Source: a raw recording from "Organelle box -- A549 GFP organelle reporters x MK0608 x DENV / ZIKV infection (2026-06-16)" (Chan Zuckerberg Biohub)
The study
Live human A549 lung adenocarcinoma cells carry one GFP organelle marker and one mCherry virus reporter. Wells combine no infection or dengue/Zika infection with MK-0608, an inhibitor of viral genome replication, or its solvent DMSO. The collection allows organelles and reporters to be compared across these arms.

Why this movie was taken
It is one of 9 fields of the uninfected, DMSO control for this marker; fields of one well may overlap and are not independent. Top left: GFP-SEC61B (endoplasmic reticulum), maximum projection that may not span the whole cell depth. Top right: label-free phase, one plane. Bottom left: mCherry pAL40, a dengue infection sensor; from general knowledge, such sensors are anchored in the endoplasmic reticulum and enter the nucleus once cut by viral protease. Bottom right: merge, GFP green, mCherry magenta. Spinning-disk confocal, 0.353 µm per pixel. Only 4 frames, at 0, 6, 12 and 18 h after the first, so cells can move, divide or detach unseen. Fixed contrast, gamma 0.7, bright parts may saturate; no bleaching, drift or focus correction.

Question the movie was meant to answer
Without virus or drug, how do the cells, the SEC61B signal and the sensor's distribution look over 18 h, and does anything change?

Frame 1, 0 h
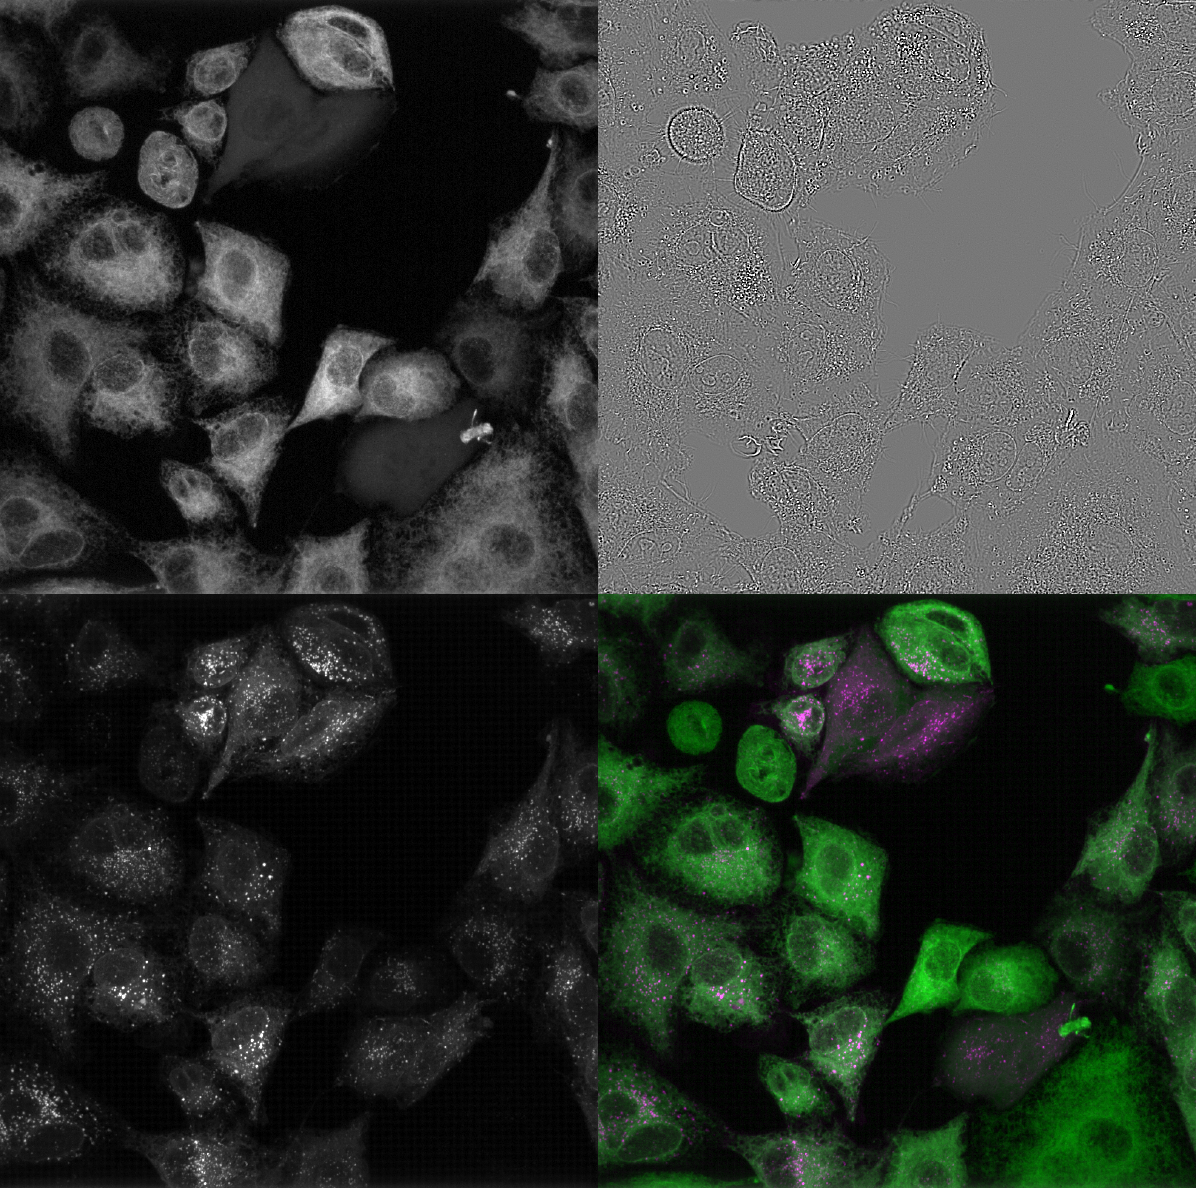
These A549 lung epithelial cells are uninfected and were given only DMSO, so they provide the baseline for ER organisation and for the dengue sensor without viral protease. SEC61B is a subunit of the translocon, through which new secretory and membrane proteins enter the ER. Its GFP tag outlines nuclear envelopes and a network that is dense around nuclei and lacier toward the thin cell margins, as expected of an intact ER. Dengue and Zika replicate on remodelled ER membranes, which is why this organelle is worth comparing across the arms.

The sensor appears uncut: no nucleus clearly outshines its cytoplasm. It gives a faint cytoplasmic and nuclear-rim signal, consistent with ER anchoring, plus many bright puncta, often clustered beside the nucleus. These are probably lysosomes or related compartments, where red proteins of the mCherry family keep fluorescing [PMC3931630], though no marker here tests that.

Expression varies. Two adjoining cells beside the open gap and another lower down show only a diffuse GFP signal that runs through cytoplasm and nucleus, with no SEC61B network or rim. The sensor still outlines nuclei in the two by the gap, so their ER membrane is present and it is the ER-localised tag that is missing. At the gap edge, a sensor-rich cell is partly wrapped by a second one, whose nucleus is squeezed into a crescent.

Most cells are spread and attached in a subconfluent layer covering about 60% of the field. Two have compacted. A spherical one lacks a nuclear rim, which favours mitosis over detachment without proving it; an oval one beside it has irregular ER-free spaces and no clear nucleus.

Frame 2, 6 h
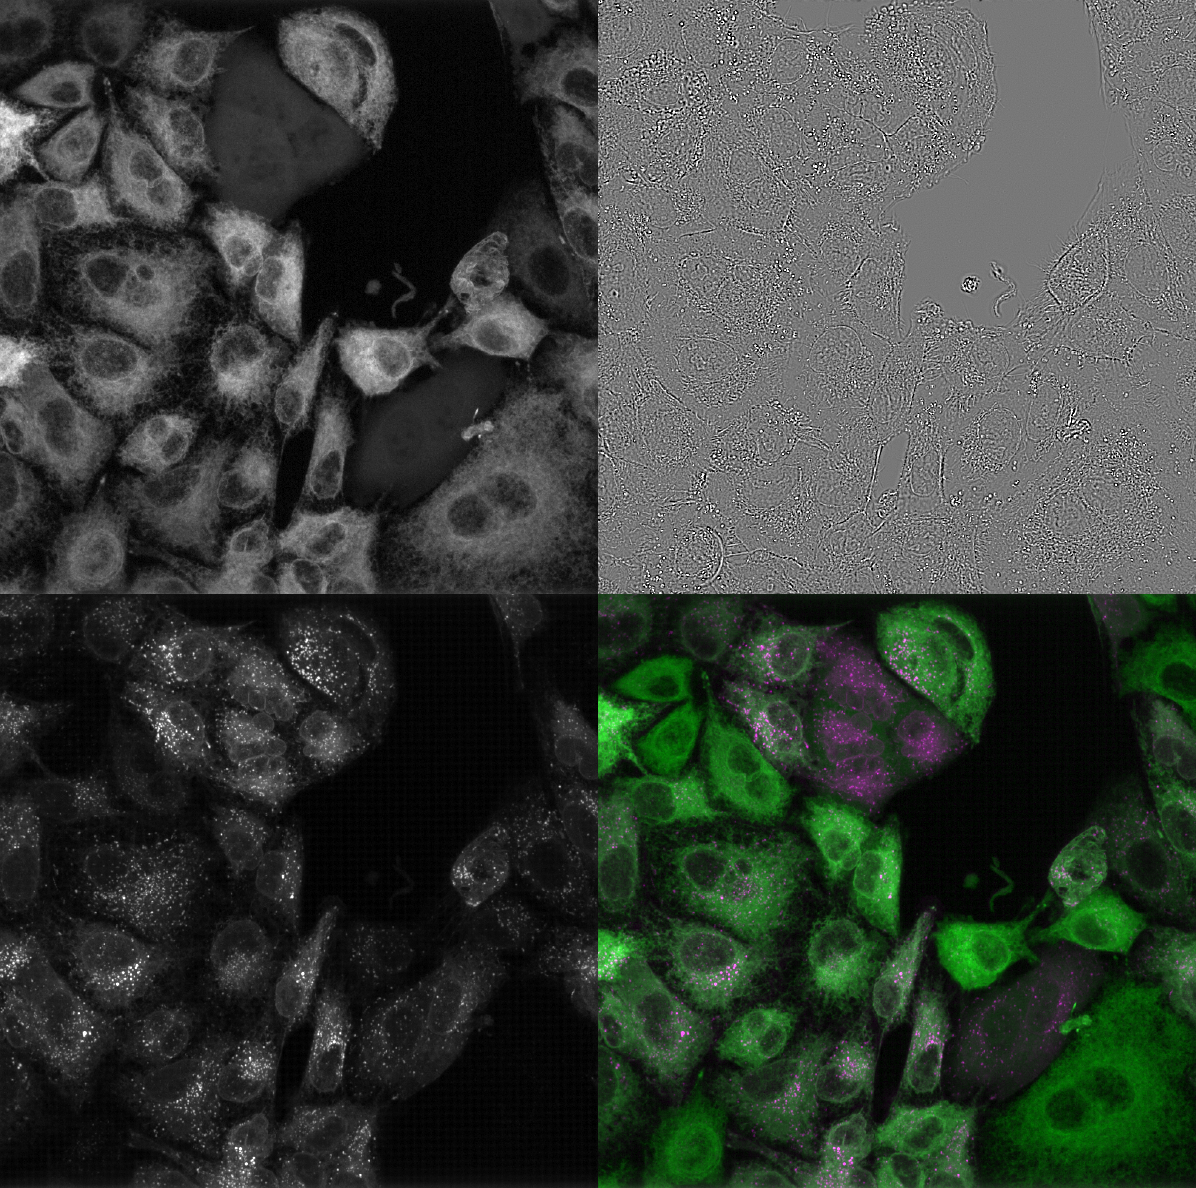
The uninfected cells keep spreading, migrating and probably dividing, and the layer now covers nearly 80% of the field, mainly on the side away from the large gap. Where the spherical cell sat at 0 h, two smaller, flattened cells now lie side by side, sharing its clear SEC61B network and near absence of sensor. That favours division over detachment, though six unseen hours leave migration possible. In place of the oval compact cell lies a spread, sensor-poor cell with two touching nuclei, so it probably passed through mitosis too, perhaps without completing cytokinesis. The patch without an ER-localised GFP network has gone from two nuclei to about four, several of them lobed, as the sensor's nuclear rims show. Both cells have therefore probably divided, and all still lack the network, suggesting a stable expression state.

The SEC61B-bright pair has moved apart, apparently still joined by thin processes. Near them, one cell is compact with large ER-free spaces, so it may be rounding for division or be stressed.

At the gap edge, the crescent-shaped ER-free space has lengthened into two segments around the sensor-rich cell. It excludes the sensor as well, so it is probably the flattened nucleus or nuclei of the wrapping cell. Outer cells in entosis, where one cell enters another, have such nuclei [PMC7563411], but simple overlap could also produce them.

Elsewhere the ER keeps its nuclear rims and peripheral network. The sensor stays punctate and cytoplasmic without nuclear accumulation, as expected without viral protease.

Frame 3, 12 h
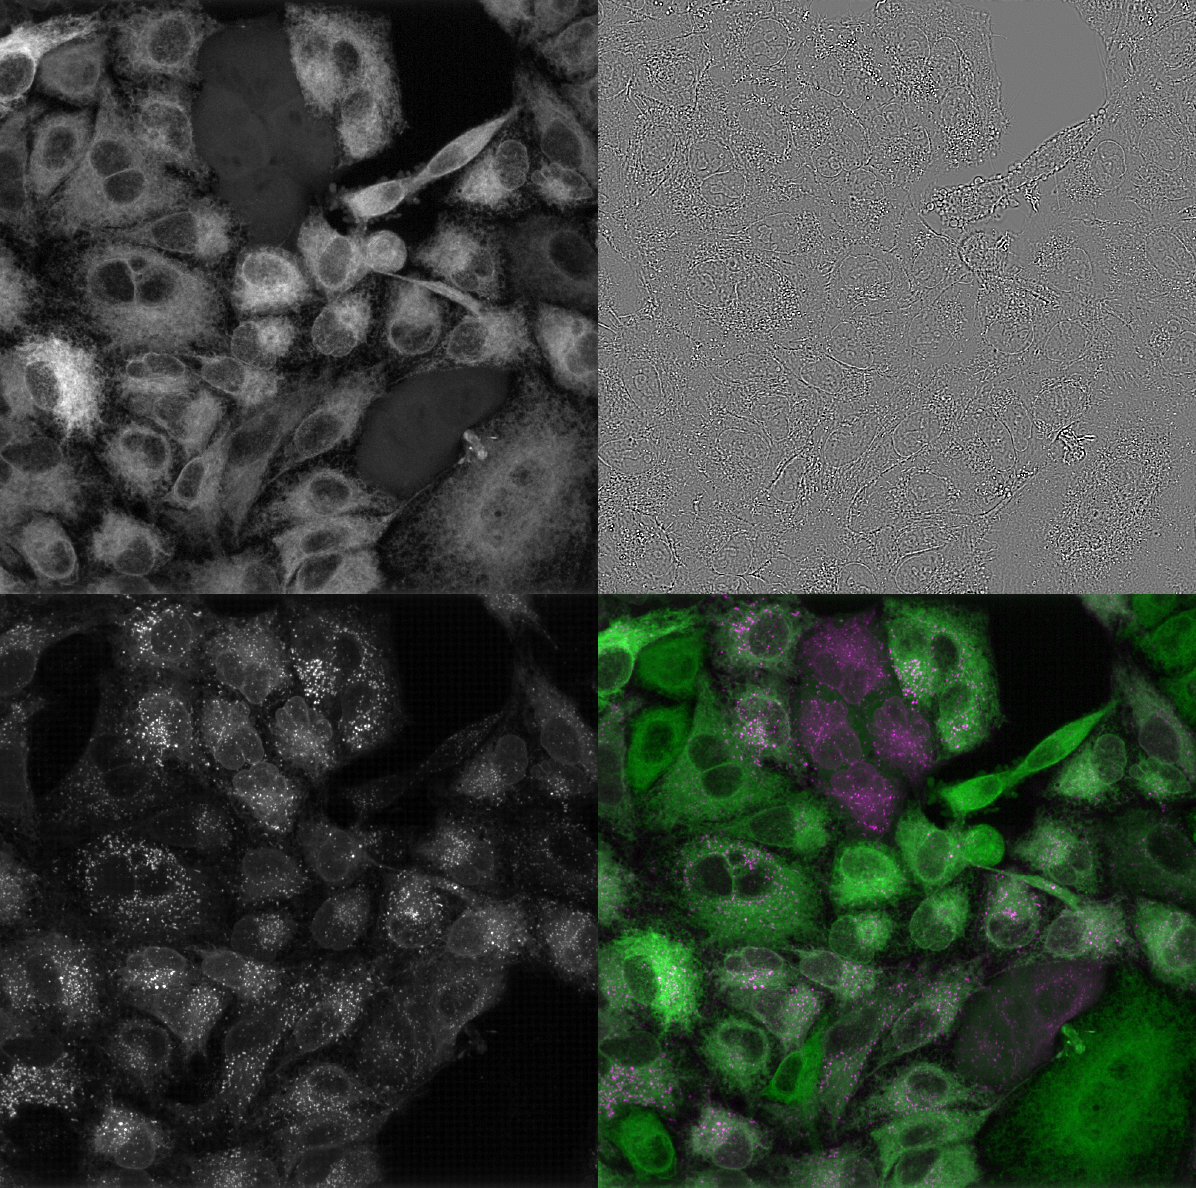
The uninfected layer keeps closing by migration and spreading, probably with division, and now covers about 90% of the field. Small, flattened cells now occupy most of the lower gap, leaving open space mainly above it. Two spindle-shaped cells, lying end to end, reach across the remaining gap; their strong SEC61B and weak sensor suggest they are the earlier bright pair, though six unseen hours prevent certainty. Blebs cover their margins in phase, which suggests contraction, retraction or stress. A rounded SEC61B-positive, sensor-poor cell nearby could be entering division or detaching.

The gap-edge cells have spread. Where the crescent lay, nuclei of ordinary oval shape now sit side by side, at least two and probably three in the region. If the crescent was the wrapping cell's nucleus, it has regained its shape as the sensor-rich cell flattened or left, which fits overlap or a reversible cell-in-cell arrangement; division could have added a nucleus. The compact cell with ER-free spaces can no longer be identified, so its fate is unknown.

The patch without a SEC61B network still holds about four sensor-outlined, often lobed nuclei, supporting a stable expression state. The cell that probably arose from the oval compact one still has two touching nuclei, so it remains binucleate rather than separating. In a large multinucleate or lobed cell, sensor puncta now spread around the nuclei, probably through organelle traffic. Sensor still stays out of nuclei, and ER networks remain intact.

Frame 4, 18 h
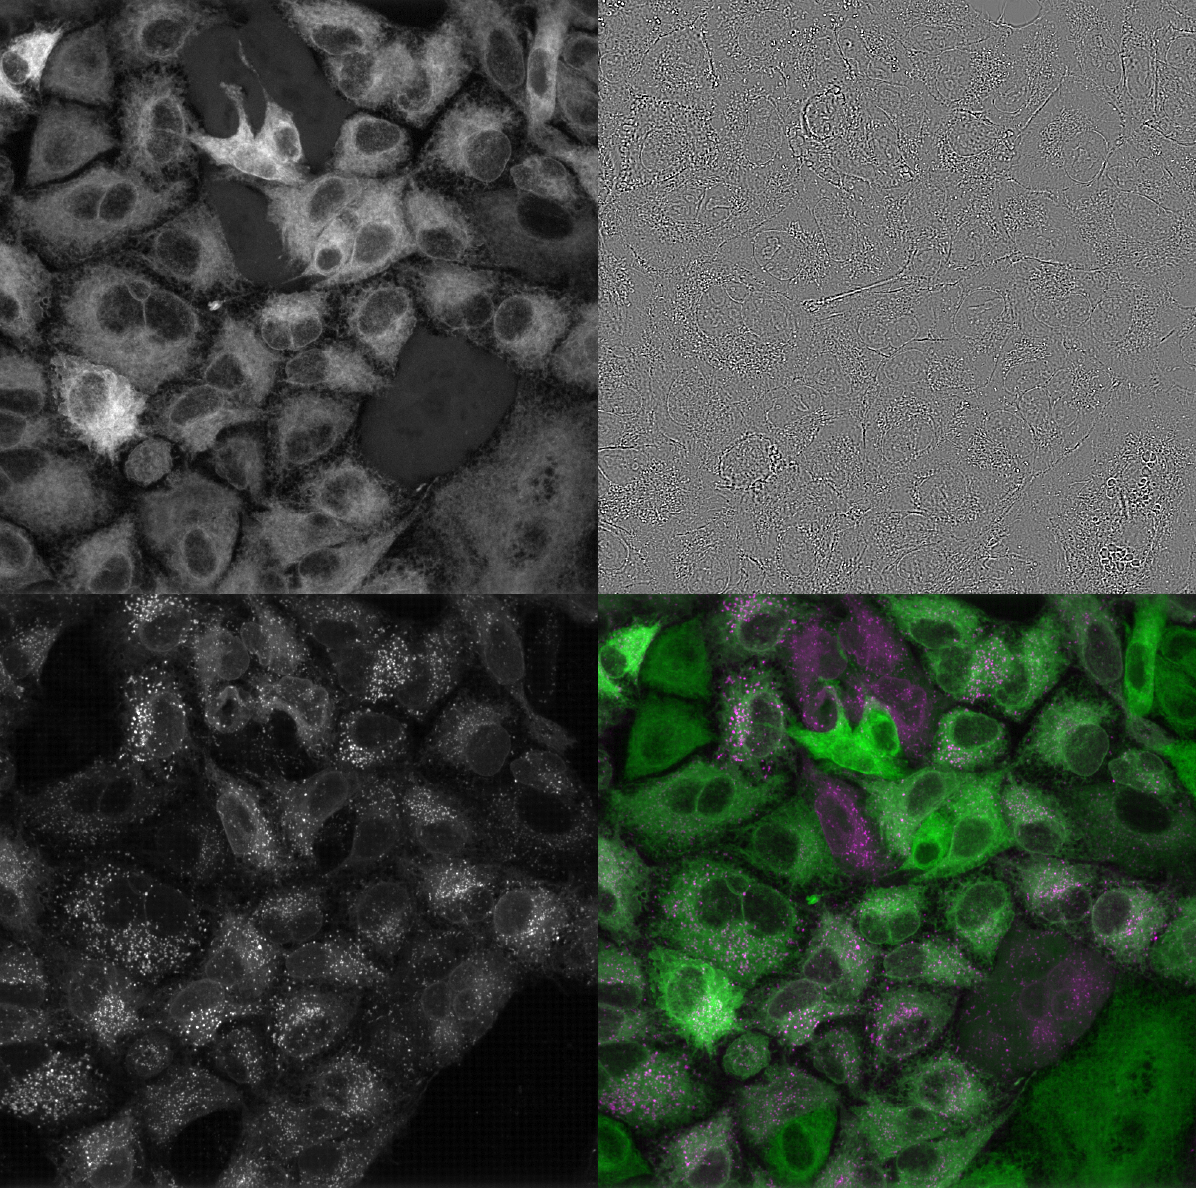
The uninfected layer has become nearly confluent: epithelial cells have migrated and spread across most of the remaining gap, probably with division adding cells. The spindle-shaped pair has gone from it. A branched, SEC61B-bright, sensor-poor cell or pair with two nuclei now lies among the cells that lack a SEC61B network, possibly the same pair after invading the layer. One thin process runs along the border between two of them, as expected if it pushes along cell junctions. It divides the patch, leaving one of those cells alone on the far side, and beside a second process another has compacted to about 12 µm across. All still lack the network, again favouring stable expression. Nearer the old gap, a small SEC61B-bright, sensor-poor cell is wedged between larger neighbours; it could be the cell rounded at 12 h, spread again.

Near the SEC61B-brightest cell, another has rounded up, with mottled ER and no clear nuclear rim. It is probably entering mitosis, though it could be detaching.

The giant sensor-negative cell, whose two nuclei were plain at 6 h, has gradually lost about a fifth of its SEC61B signal since 0 h. It now has several round, ER-free spaces near its nuclei, with clusters of rings in phase. These are probably vacuoles or lipid droplets, possibly from stress, and show that change can occur without virus or drug.

Elsewhere ER networks persist, and sensor puncta shift within cells without nuclear accumulation, so the baseline holds through 18 h.

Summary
These uninfected A549 cells grow as a spreading epithelial layer while keeping a continuous ER, the site where SEC61B-containing translocons admit new proteins. The dengue sensor is probably anchored in that membrane and should reach nuclei only after viral protease cuts it, as in a published sensor of this type [PMC9640912].

At 0 h cells covered about 60% of the field, with a large open gap and two compact or rounded cells. By 6 h two flattened cells and a binucleate one stood there, and a patch lacking a SEC61B network had gone from two nuclei to about four, so division is likely though unseen. By 12 h cells filled the lower gap and two SEC61B-bright spindle cells reached across the remainder. By 18 h the layer was nearly confluent, a branched SEC61B-bright cell or pair lay among the network-lacking cells, and at least one cell had rounded up. Most cells kept nuclear rims and a peripheral ER network. Sensor puncta, possibly lysosomal, rearranged in the cytoplasm without clear nuclear accumulation.

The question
Largely answered for this field. All four frames show the same baseline: SEC61B marks nuclear rims and a network, and the sensor stays faint and punctate outside nuclei. Three other fields of this well agree. What changes is mainly the population, with more, often smaller cells raising coverage from about 61% to 97%. Individual ER changes also occur, notably round ER-free spaces in the giant cell at 18 h. A dengue-infected field of the same experiment looks different: by 12 h the sensor fills most nuclei and SEC61B gathers in bright masses beside them. Neither occurs here.

Six-hour intervals hide divisions, deaths and cell identities, and fields of one well are not independent. Projection places cytoplasm over nuclei, so weak nuclear sensor could be missed. Sensor-negative cells cannot report infection.

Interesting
1. SEC61B and the sensor vary independently and each state lasts. Cells with diffuse GFP lack a SEC61B network from 0 to 18 h, even as nuclei in their patch double, and the two probable daughters of the cell that was spherical at 0 h both stay nearly sensor-free. The diffuse signal also enters nuclei, so it may be autofluorescence or GFP freed from SEC61B; the sensor's nuclear rims show that these cells still have ER. This suggests inherited silencing, loss of the tag, or differing transgene insertion. I am fairly confident of stability, less so of inheritance. Frequent imaging, then sorting and regrowing such cells, would test it; sequencing the tag and staining endogenous SEC61B would show what is missing.

2. Multinucleate cells persist without visibly dividing, including the giant sensor-negative cell, which becomes vacuolated or lipid-laden by 18 h. One binucleate cell probably arose in this movie: it replaces the oval compact cell by 6 h and still has two touching nuclei at 18 h, as failed cytokinesis would leave. The persistence is fairly certain, the cause is not. DNA content, senescence markers, and lipid and lysosome dyes could separate polyploid, ageing and stressed cells.

3. Cells push between or around one another. A sensor-rich cell is wrapped by one with a crescent nucleus at 0 and 6 h, and rounder nuclei lie side by side there by 12 h. At 18 h the branched SEC61B-bright cell coincides with a gap in its neighbours' sensor signal and sends a process along their border, suggesting displacement rather than lying on top. Overlap or reversible cell-in-cell invasion could explain the first case. Confidence is low to moderate. Z-stacks with membrane labels and ten-minute intervals would test this.

